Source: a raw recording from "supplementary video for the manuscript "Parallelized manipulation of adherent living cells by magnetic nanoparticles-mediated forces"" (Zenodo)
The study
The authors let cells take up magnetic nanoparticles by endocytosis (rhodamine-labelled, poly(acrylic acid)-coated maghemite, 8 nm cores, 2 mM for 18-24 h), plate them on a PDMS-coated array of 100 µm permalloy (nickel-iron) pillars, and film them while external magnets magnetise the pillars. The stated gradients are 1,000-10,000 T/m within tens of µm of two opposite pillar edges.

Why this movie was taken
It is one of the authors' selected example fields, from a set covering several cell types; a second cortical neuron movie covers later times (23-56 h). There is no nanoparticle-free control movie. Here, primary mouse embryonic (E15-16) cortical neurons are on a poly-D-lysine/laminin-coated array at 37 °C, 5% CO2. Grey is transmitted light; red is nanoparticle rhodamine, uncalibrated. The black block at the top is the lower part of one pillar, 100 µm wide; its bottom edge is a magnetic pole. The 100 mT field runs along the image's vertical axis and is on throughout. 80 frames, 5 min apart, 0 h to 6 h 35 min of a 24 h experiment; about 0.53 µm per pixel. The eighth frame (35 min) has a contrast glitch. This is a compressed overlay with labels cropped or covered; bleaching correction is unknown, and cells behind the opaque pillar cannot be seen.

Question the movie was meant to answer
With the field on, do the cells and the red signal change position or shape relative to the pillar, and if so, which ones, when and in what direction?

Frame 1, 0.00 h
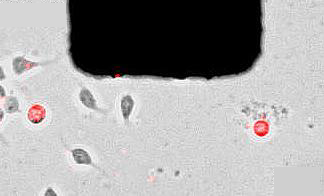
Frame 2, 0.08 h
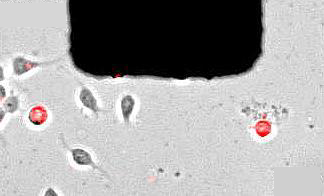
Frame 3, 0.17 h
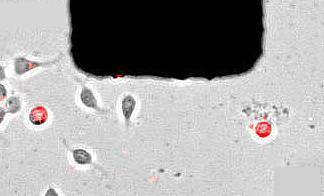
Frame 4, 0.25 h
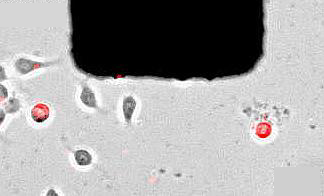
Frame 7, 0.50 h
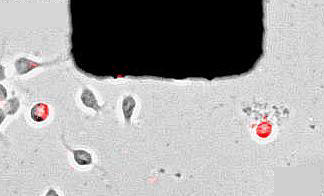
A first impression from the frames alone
Rhodamine shrinks from nearly the whole cell to a narrow cap on the pillar's side before the cell leaves. Seen: label covers almost the whole cell at 0 h, about half by 0.67 h, and only a bright narrow cap by 1.67-2.25 h. The opposite side becomes dark and label-free. The second loaded cell stays fully labelled over the same period, so uniform bleaching or a shared display threshold explains this poorly. Early on, the label-poor zone moves from the bottom to the side, so the cell probably also rolled. Inference: endosomes may have been packed against one side by the magnetic gradient, or gathered by the cell itself as in capping or polarisation. The cap points well off the line to the nearest pole corner, which a pure pull toward that corner does not predict.

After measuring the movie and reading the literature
Magnetic label shifts to one side of neuron
In one of two round, heavily loaded neurons, the red particle label went from covering most of the cell to a bright crescent on one side over about two hours; the early shift probably reflects the cell rolling or its load moving, while the later thinning could be fading alone.

Several decisive tests cannot be run here: there is no z-stack, no unclipped red channel and no field-off control. What follows about cause is inference from one cell.

The observation is real in 1 of 2 round, heavily labelled neurons. Its label covers 0.83 of the disc at the start, about half at 0.67 h and 0.21 at 1.75 h, then about 0.20-0.30 until the cell leaves by frame 30. The left side empties while the right brightens. The second cell stays fully red, but its red is clipped, so it cannot serve as a control.

The change has two parts. In the first 40 minutes the label's axis swings by about 60 degrees, from upper right to right, as coverage falls to half. A display cut-off applied to the first images gives the wrong axis, 48-56 degrees, so fading does not explain this part. After frame 12 the axis is steady and the crescent thins. Here the same cut-off applied to frames 9-12 reproduces the later size, offset and direction. Faint objects fade over this time too. The compressed, clipped overlay could therefore have produced the later narrowing.

For the early part I favour rolling of a load that was already one-sided, at about 0.4. A cap of half-angle 66 degrees would cover 0.83 of the disc face-on and 0.24 edge-on, though the second figure may owe something to fading. A tilting cap fits the early frames better than an edge-on cap of varying size at thresholds 20-60, but not clearly at 70-120, where blurred packing cannot be excluded. Packing of endosomes, about 0.25, remains a serious rival.

The reader thought the cap pointed the wrong way for a magnetic pull. A simple magnet model says otherwise: beside and below a pole corner the force is nearly horizontal, -22 to +17 degrees, against -0.3 +/- 11.8 observed and 51 to the corner. This fits magnetic alignment without proving it, and does not tell rolling from packing.

Other cells do not settle it. In S9 the change itself is not seen. Of three cells measured, one carries its label along the modelled force, one away from the pole and one is undecided. The second round cell shows no consistent offset while moving.

The source paper already describes this cell's enriched region and protrusion at 2 h 10 min and proposes endosome accumulation at the membrane. What is left is the earlier time course, the turn of the label and its agreement with the local force.

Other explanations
1. Magnetic packing of endosomes to one side, about 0.25. For: right band rises while left empties; direction fits the model; the paper proposes endosomes pulled to the membrane. Against: the swinging early axis and the low-threshold shape fits. Not excluded at thresholds of 70 and above. The right-band rise is also expected from viewing a cap edge-on.
2. Fading through a display cut-off. About 0.15 as the main cause of the whole change, but sufficient for the part after frame 12: a cut-off on the frame 9-12 image reproduces later size, offset and angle, and faint objects fade then. Against for the early part: wrong axis (48-56 deg), and debris falls only about 20% over frames 1-7, with noise. The needed dimming to about 0.55 is not seen in the right band, but that band is partly clipped.
3. Cell-driven polarisation before protrusion, without magnetic cause, about 0.15. For: dark protrusions appear on the capped side in frames 27-29, just before the cell moves. Against: the axis match, which has roughly a 1 in 9 chance of occurring within 20 deg for one cell.
4. Focus drift or registration, about 0.05: radius stable, drift about 1 px at most.

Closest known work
Nearest, opened: PMC7555211, the source: same cell, same enriched region, same proposed magnetic endosome accumulation. Left as new: the 0-2 h time course, the early turn of the label axis, and the comparison with local force direction.
PMC5962660 (opened, passages): review; nanomagnetic forces sort Tau around a 180 degree axis in cortical neurons (Kunze 2015). Same idea of induced asymmetry; different read-out, no rolling.
PMC5006615, PMC2850365, PMC8946034 (abstracts only): magnetic particles or endosomes moved in cells, and micromagnet methods.
Two searches aimed at whole-cell rotation found no match, in titles and abstracts of open PMC only.

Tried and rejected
My first draft said uniform dimming was excluded and that all thresholds lay above simulated packing. Both were too strong: the cut-off test reproduces the late narrowing, and blurred packing reaches +0.010. Cell 2 as bleaching control: clipped. Label conservation: untestable. Inner-edge curvature: positive early at threshold 40, not significant at 60 (p = 0.13). Moving cell 2: offsets of 1.1 px or less, scattered angles. Mid soma of S9: label away from the pole. Upper-left loaded cell of the main movie: segmentation returned nothing, so not scored. The first, sharp-cornered force model gave -18 to 24 deg. Pillar height and magnetisation were scanned, not known.

